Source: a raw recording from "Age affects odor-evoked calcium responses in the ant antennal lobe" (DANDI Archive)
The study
Two-photon calcium imaging of the antennal lobe in living clonal raider ants (Ooceraea biroi), about two weeks old (nurse-like) or two months old (forager-like), given five general odorants, two alarm pheromones or paraffin oil solvent. It asks whether odour coding differs with age.

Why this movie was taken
It is one of many recordings in that comparison, not chosen for what it shows. An 18-day-old worker (line B; ie1-DsRed, ObirOrco-QF2, 15xQUAS-GCaMP6s) receives the alarm pheromone 4-methyl-3-heptanol at 48% in paraffin oil, triggered from 2.4 to 7.4 s. GCaMP6s reports calcium in Orco-positive olfactory sensory axons in glomeruli. Right antennal lobe; up lateral, right anterior. Top row: mean of 4 planes, 25-70 µm deep; bottom: mean of 4 planes, 85-130 µm. Left: fluorescence, contrast set per row. Right: dF/F against the first 3 volumes (dark grey none, brighter a rise, black a fall). 40 volumes, 1.21 s apart, 0 to 47.18 s; 0.385 µm pixels. Only 8 of 33 planes are used, so some glomeruli are missed. Planes are aligned in x and y only; depth shifts can cause flicker or mottling, and bleaching slow dimming.

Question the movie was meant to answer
Does calcium in the glomeruli change around the odour, and if so where, when and for how long?

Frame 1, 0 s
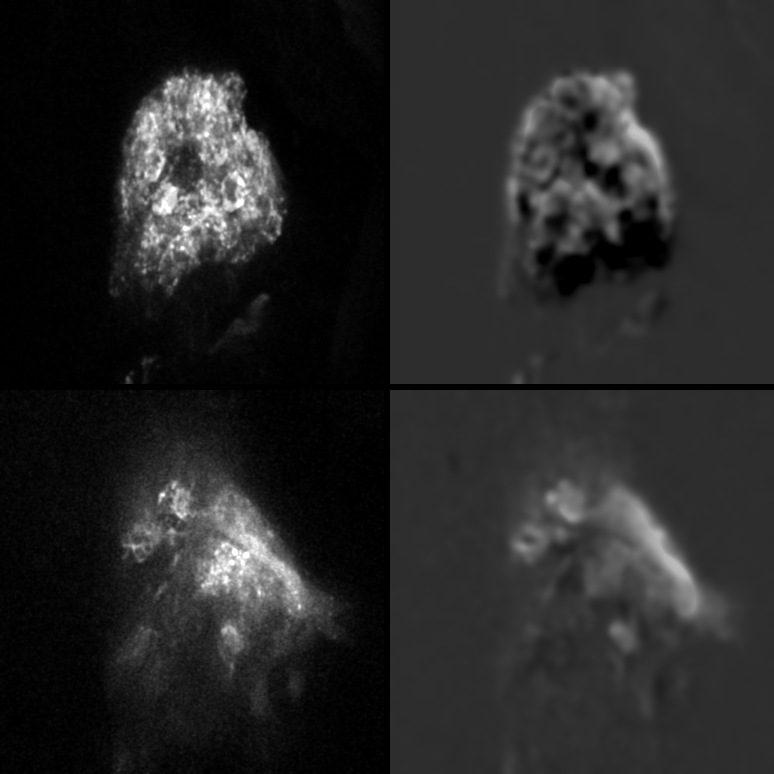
The antennal lobe is the ant's first olfactory relay, and what we see here is the sensory input to it. Each olfactory neuron in the antenna typically expresses one tuned odorant receptor along with the co-receptor Orco. Axons sharing a receptor generally converge on one glomerulus, where they drive projection neurons and local interneurons, which are unlabelled here. When odour opens the receptor channels, spikes reach the axon terminals, calcium enters and GCaMP6s brightens, then decays over a second or more. Earlier work in this species found that alarm pheromones activate only a few glomeruli, so 4-methyl-3-heptanol should test a small part of this map.

Odour has not yet been delivered, so this is baseline. Resting GCaMP6s outlines a densely packed superficial lobe, with some glomeruli bright at the rim, where sensory terminals probably concentrate. Deeper, the axons form a few separate glomeruli and a streaked anterior band, probably fibres entering from the antennal nerve.

The dF/F is already uneven, with a fall along the medial edge of the superficial lobe and rises along the anterior edge at both depths. This edge-following, paired pattern most likely reflects tissue shifting during the baseline volumes, although spontaneous activity cannot be excluded. A real response must stand out from it.

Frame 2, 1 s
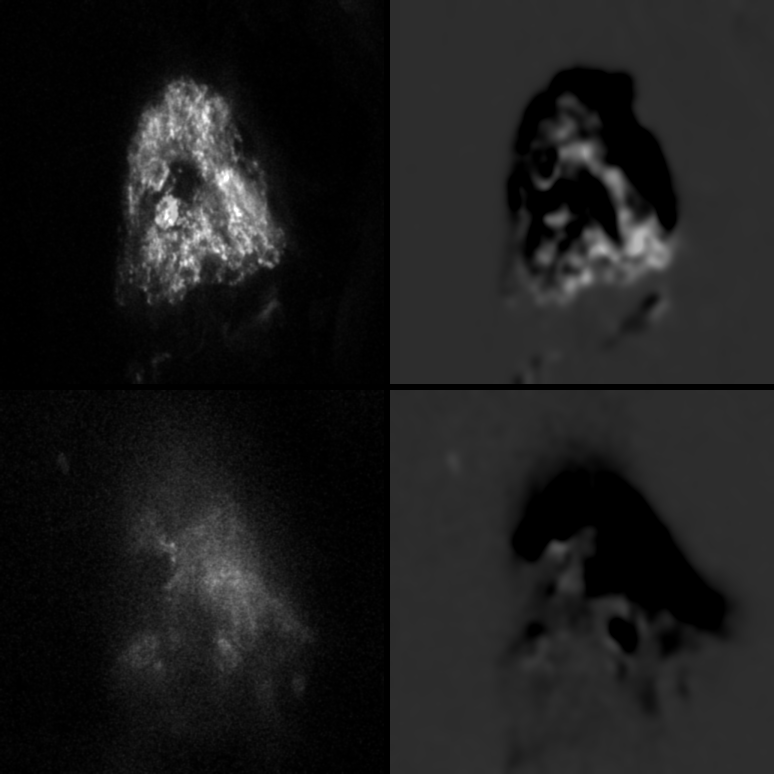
The lobe itself has moved, probably in depth or tilt, and this is not an odour response because delivery begins only at 2.4 s. Between these volumes, the superficial lobe loses its anterior-lateral shoulder and extends medially. Deeper, the two lateral glomeruli largely disappear, the anterior fibre band dims sharply, and a rounded, probably glomerular profile stands out more clearly toward the medial, posterior side. Falling calcium would dim terminals in place but would not reshape the lobe or exchange one set of profiles for another. Movement of the living ant's brain, perhaps from muscle or gut activity or haemolymph pressure, is more likely.

The dF/F roughly reverses, with the medial edge now rising and the anterior edge falling at both depths. This strengthens the earlier motion reading. Both volumes also contribute to the baseline, so their deviations partly mirror each other, and later dF/F edges will inherit that bias. A convincing response should brighten an identifiable glomerulus while its outline and neighbours stay put.

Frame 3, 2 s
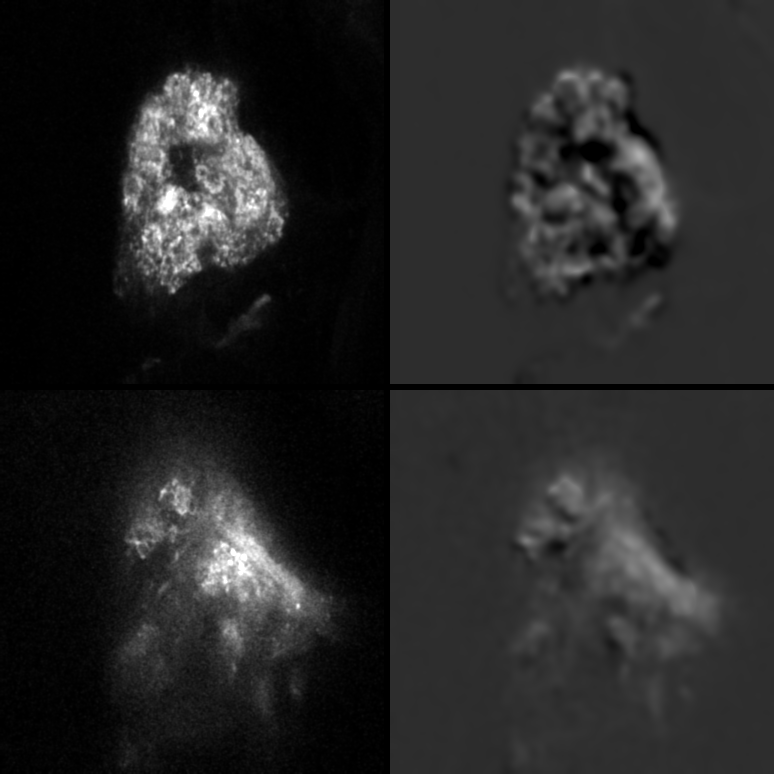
The antennal lobe has swung most of the way back, so many sensory terminals are in view again, though not yet at quite their original depth or tilt. The anterior bulge of the superficial lobe returns, its medial extension retracts and the landmark glomerulus is back in place. However, the ring-shaped glomerulus seen in the anterior half at 0 s is still missing, and a smaller ring-like profile sits against the unlabelled core instead. Deeper, the two lateral glomeruli and the anterior fibre band reappear while the medial-posterior profile fades. Such a reversal fits a passing movement of the brain much better than calcium entry, which should not bring back a whole set of outlines at both depths.

This volume starts about when the valve is triggered, and the odour must still reach the antenna, so a response would be barely beginning at most. The deep dF/F rise is broad and includes the fibre band, probably because the displaced, dim volume lowered the baseline. That bias could mimic a lasting weak rise here. The bright glomerulus medial to the unlabelled core stays recognisable throughout, making it a useful landmark for judging later changes.

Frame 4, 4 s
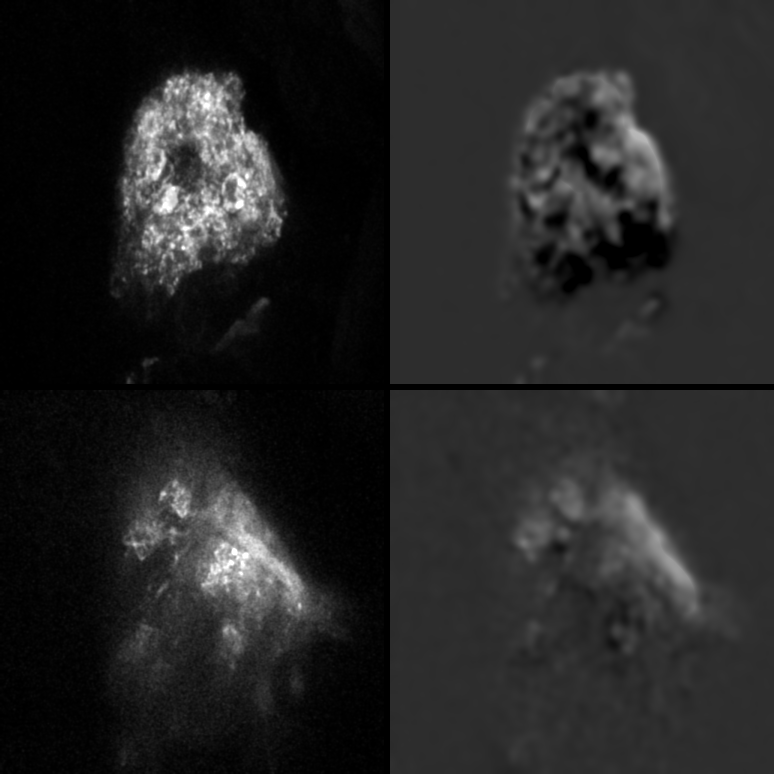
The odour valve has now been open for over a second, so odour should be reaching the antenna, but no glomerulus yet shows a convincing calcium rise. The lobe has instead finished returning to the position it held at 0 s. The ring-shaped glomerulus in the anterior half of the superficial lobe, present in the first volume and lost in the next two, is back, yet its position shows no matching discrete dF/F rise. It was therefore brought back into the sampled planes rather than activated.

The strongest dF/F change is a fall along the medial and anterior-medial margin, opposed by a rise along the anterior edge. This is nearly the same pattern as at 0 s, before any odour, so it reflects where the lobe sits relative to a baseline that includes two displaced volumes, not odour-evoked inhibition or excitation. Deeper, the rise has narrowed to the outer margin of the fibre band, and the two lateral glomeruli show only weak elevation, no brighter than at 0 s. The landmark glomerulus stays bright without a clear gain. A small response could still be hidden by the biased baseline.

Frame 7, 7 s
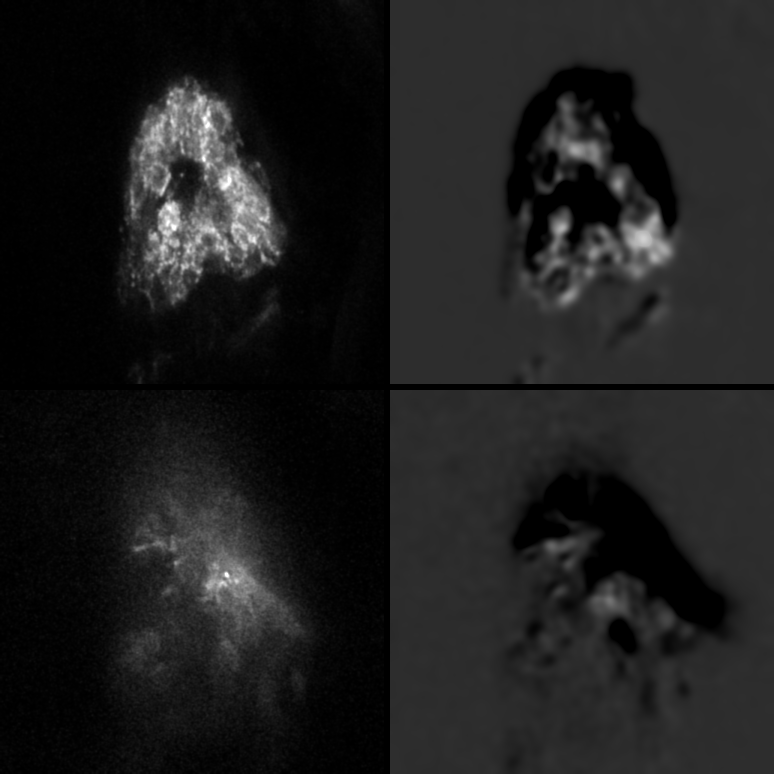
The antennal lobe holds fairly still for two volumes during the odour, then shifts abruptly, so the large change at the end is tissue movement rather than a wave of sensory activity. While it is steady, the more lateral of the two deep glomeruli looks modestly raised in dF/F within an unchanged outline. Its fluorescence, however, only regains the level it had at 0 s, before odour, and its neighbour and the fibre band are elevated too. The baseline lowered by the dim volume explains this better than odour-evoked calcium, so it is a weak candidate at most. No other glomerulus brightens by 6 s, over three seconds after the valve opened.

Within one volume, both deep glomeruli then largely vanish, the fibre band dims, and the superficial lobe loses its anterior-lateral shoulder as its landmark glomerulus slides about 7 µm medially. The medial rise and broad lateral-anterior fall resemble the pre-odour displacement at 1 s. Alarm arousal might trigger such movement, but that earlier episode argues against assuming it. Terminal calcium cannot be followed here, just as the valve is about to close.

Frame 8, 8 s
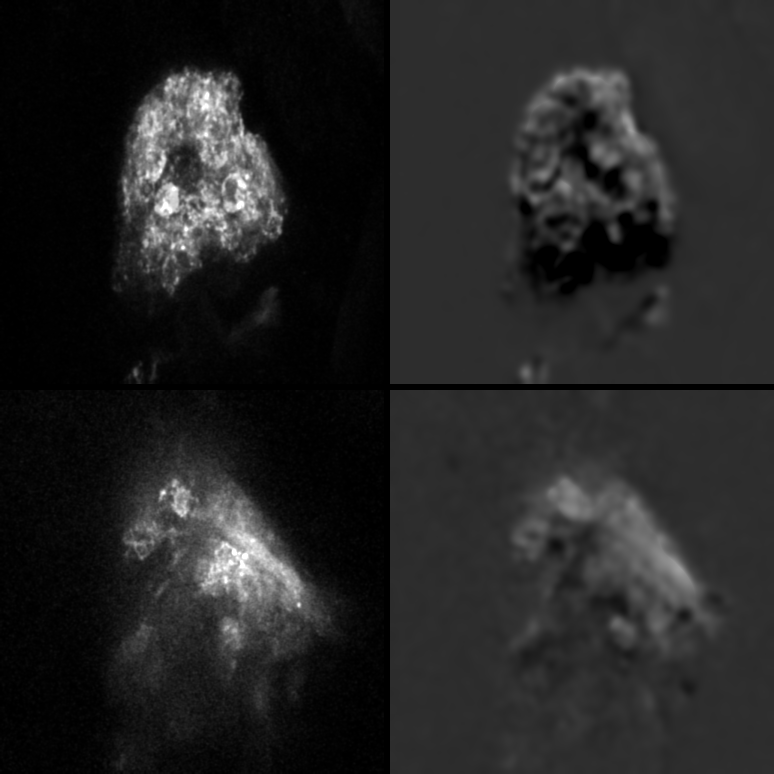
The antennal lobe has swung back within one volume, about a second after the valve closed, and with its terminals in view again one deep glomerulus begins to look activated. At the medial end of the fibre band, a round patch that was dim through 6 s is now about a quarter brighter, and brighter against its immediate surroundings, although the lobe has returned to nearly the same position as at 4 to 6 s. A local gain in matched tissue is what calcium entering one glomerulus should look like. The delay could be odour travel plus the volume lost to movement, but one volume is not yet secure. A second patch posterior to it is also raised in dF/F, but that profile was just as bright at 0 s, so its rise is doubtful.

The two lateral deep glomeruli, the fibre band and the superficial anterior-lateral shoulder all return together, which fits passing movement rather than a burst of firing. The more lateral glomerulus again shows a compact dF/F rise, but only at its 0 s brightness, so baseline bias is enough to explain it.

The strong superficial medial fall crosses many glomeruli and follows the lobe's retracted edge, so it is probably displacement rather than inhibition.

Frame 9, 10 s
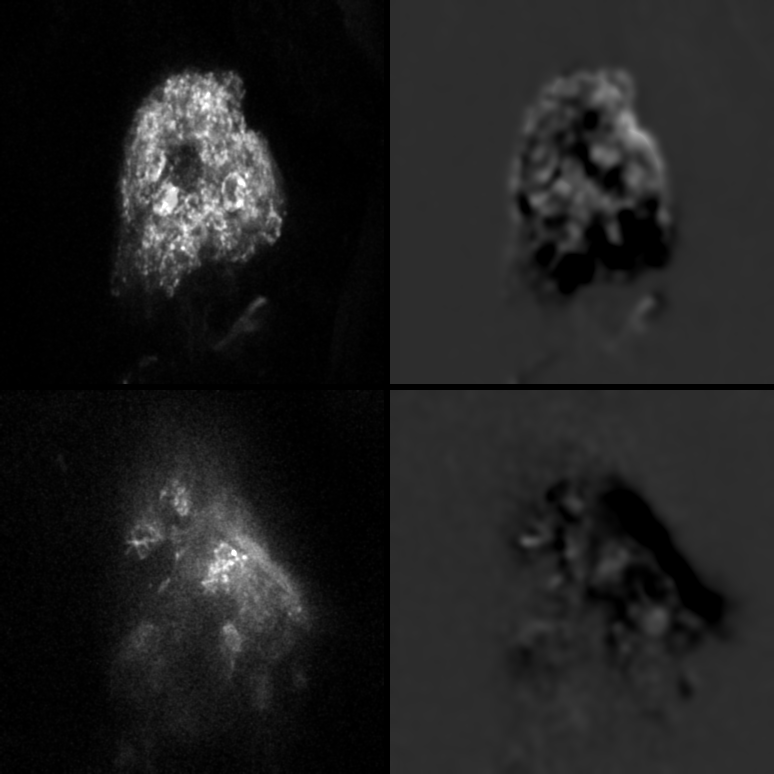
The deep antennal lobe has shifted again, just over two seconds after the valve closed, yet the round rise at the medial end of the fibre band persists while the tissue around it falls. Movement that dims the band should not leave one round patch brighter than before odour, so this strengthens the case for calcium entering a single glomerulus.

The more lateral deep glomerulus does the opposite. It loses its compact rise and is now a dimmer, smaller profile with a dark rim in dF/F. Decay of GCaMP6s after odour could lower its signal, but should not change its outline. Its neighbour also changes texture, leaving only a small bright patch.

The fibre band falls even further, from above to well below baseline along its whole anterior-lateral margin, as its edge draws inward. Axons quietening together could dim the band, but would not displace its edge, so a depth or tilt change is more likely. The superficial lobe keeps nearly the same outline, with its landmark and ring-shaped glomeruli in place, suggesting a smaller or uneven movement than at 7 s.

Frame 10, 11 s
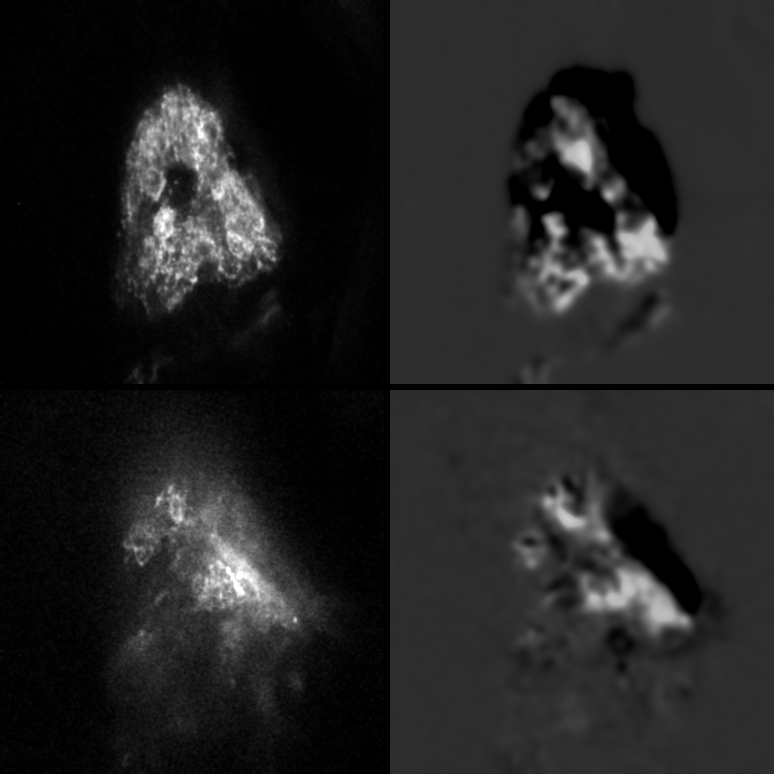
The antennal lobe has been displaced again, nearly four seconds after the valve closed, so the strongest dF/F rises so far are mainly moved tissue rather than odour-evoked calcium. The superficial lobe loses its anterior-lateral shoulder while its medial edge, landmark glomerulus and unlabelled core all move medially, much as at 7 s. The bright patch beside the core is especially telling: labelled neuropil now occupies the place the core has left, while the core's new position reads as a fall. The compact anterior-medial rise also sits where the ring-shaped glomerulus is no longer distinct and different tissue has entered.

Deeper, the two lateral glomeruli change texture but remain visible, unlike at 7 s, so the displacement is probably smaller or tilted differently there. The more lateral one gains a bright medial side against a dark lateral one, as expected from a shifted outline. The fibre band likewise pairs an inner rise with an outer fall. That inner rise merges with the round rise at the band's medial end, so the likely glomerular response cannot be judged in this volume. Recurrent body or brain movement is the likely cause of the shift.

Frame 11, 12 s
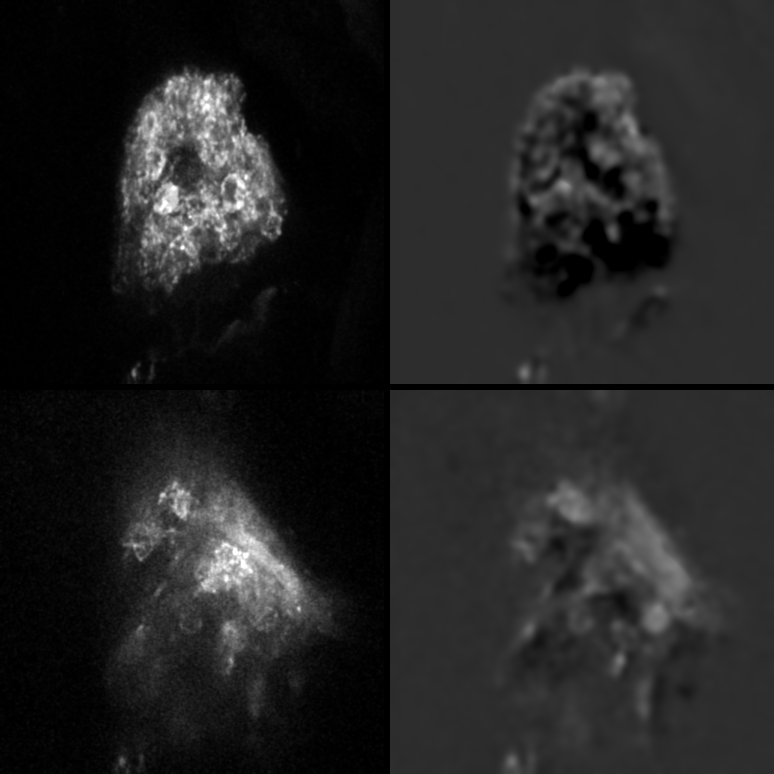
The antennal lobe has returned close to its original position almost five seconds after the valve closed, and the round rise at the medial end of the fibre band is still there. It has grown since 8 s to over 40% above its level during early odour, and the GCaMP6s image now shows a faint rounded outline where none was visible before. Because the rest of the deep lobe matches its pre-response appearance, this is best read as raised calcium in the terminals of one glomerulus, responding late and outlasting the odour pulse.

Most of the strong dF/F pattern seen at 11 s has meanwhile collapsed. The superficial anterior-lateral shoulder and the ring-shaped glomerulus reappear, while the lobe's medial edge retracts and turns from rise to fall. Sensory calcium would not be expected to reverse sign across so many glomeruli in one volume while the outline moves, so this confirms displacement.

The former candidate, the more lateral deep glomerulus, regains its compact rise with the fibre band, still no brighter than at 0 s. A rise that comes and goes with lobe position looks like baseline bias.

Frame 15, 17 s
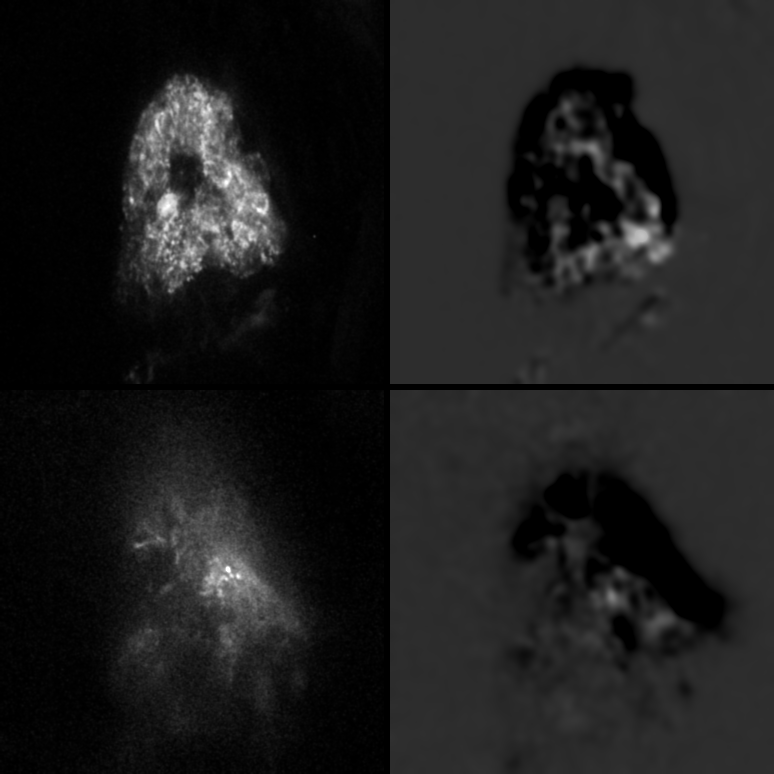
The antennal lobe holds nearly still for about four volumes, and during them one deep glomerulus stays bright, the clearest sign so far of an odour response. The round profile at the medial end of the fibre band is about 35 to 40% brighter relative to its surroundings than before odour, and remains raised at 13 s when the band's edge falls below baseline. The band and the lateral glomeruli do not share this lasting local gain. In another trial of this ant with the same pheromone, a round glomerulus in the same place also brightened at about 7 to 9 s and stayed bright, which makes odour-evoked calcium more likely than spontaneous activity.

The former candidate glomerulus, by contrast, weakens at 13 s, peaks at 15 s and eases at 16 s, in step with the fibre band. This shared fluctuation fits small depth shifts over a biased baseline.

At 17 s the lobe shifts abruptly. The superficial lateral and anterior margins draw inward while the landmark glomerulus stays nearly in place. Deeper, both lateral glomeruli largely vanish and the band dims. Unlike the medial slide at 11 s, this looks mainly like a depth change, so the extensive dF/F fall is probably not inhibition.

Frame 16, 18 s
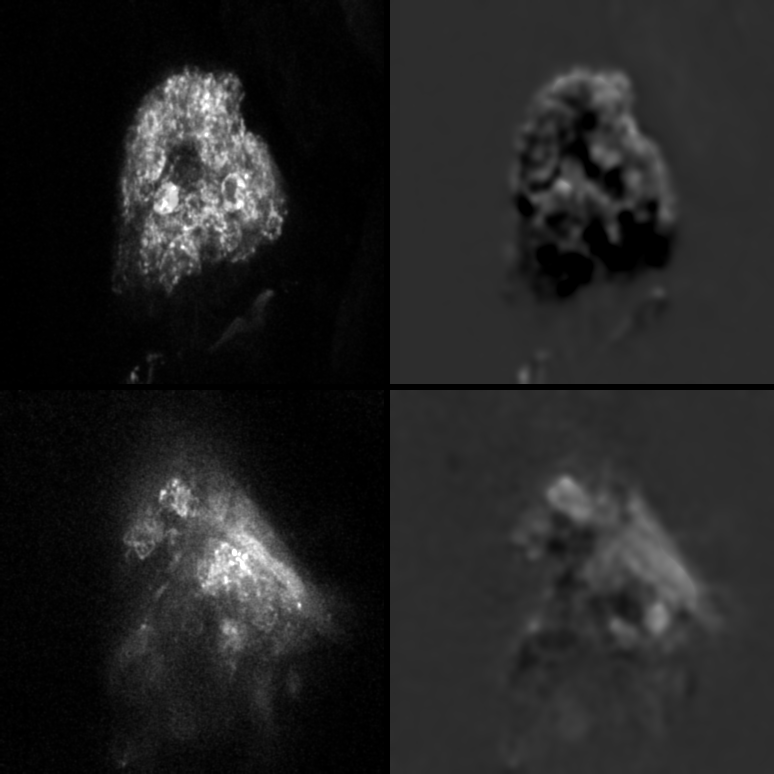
The antennal lobe has returned close to its earlier position, almost 11 seconds after the valve closed, and the responding deep glomerulus is as bright against its surroundings as before the shift. Its round profile at the medial end of the fibre band is faintly outlined in the GCaMP6s image and about 40% above its pre-odour contrast. Calcium raised for ten seconds exceeds what GCaMP6s decay alone would explain, so odour probably lingers at the antenna or these neurons keep firing. The patch posterior to it is also raised in dF/F, but no more than its own pre-odour brightness.

The profiles lost at 17 s were displaced terminals, not silenced ones. Both deep lateral glomeruli and the fibre band reappear within one volume, while the superficial lobe regains its lateral and anterior margins and its ring-shaped glomerulus. Inhibition could lift quickly, but would not restore outlines at both depths.

The former candidate glomerulus again shows a compact rise alongside the fibre band, weaker in its neighbour. Its return with position further favours baseline bias. Superficially, the medial half switches from patchy rises to a broad fall as the lateral rim rises, again fitting displacement.

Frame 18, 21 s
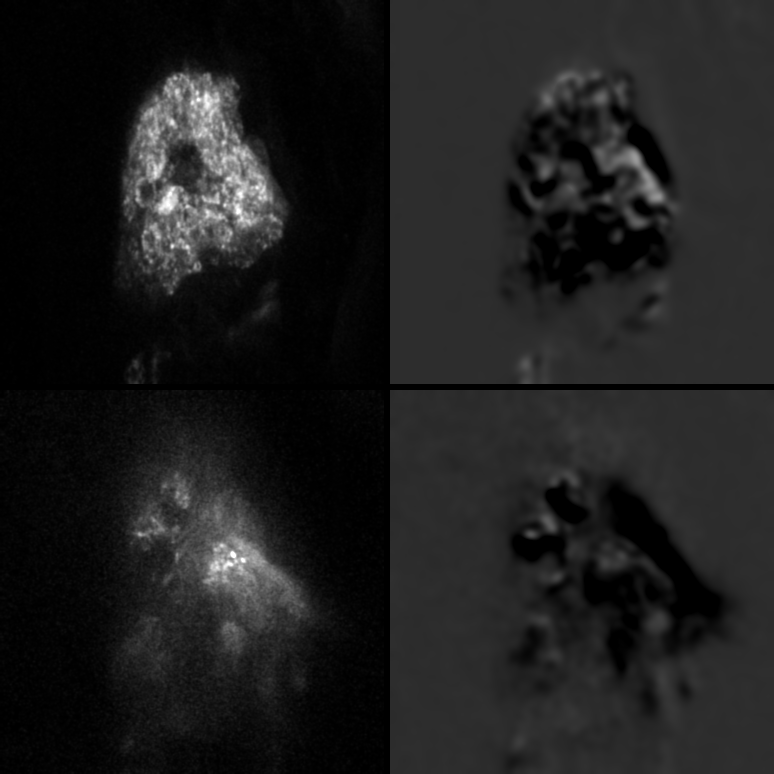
The antennal lobe holds still for one volume and then shifts again about 13 s after the valve closed, so the sharp fall at both depths is probably displacement rather than sensory axons falling silent. While it is still, at 19 s, the former candidate glomerulus weakens slightly in an unchanged outline, but by no more than its earlier fluctuations.

At 21 s both lateral deep glomeruli remain visible but dimmer and reshaped, with bright and dark parts side by side, and the fibre band loses its sharp outer edge, much as at 10 s. In the superficial lobe, the ring-shaped glomerulus is lost while another ring-like profile appears just posterior to the landmark, which stays in place. This exchange of profiles fits a change in depth or tilt.

The responding glomerulus at the medial end of the band is clear at 19 s and survives the shift. Its absolute signal drops at 21 s along with everything around it, but it stays about a third brighter against its surroundings than before odour. Its raised calcium has therefore outlasted the valve by some 13 s.

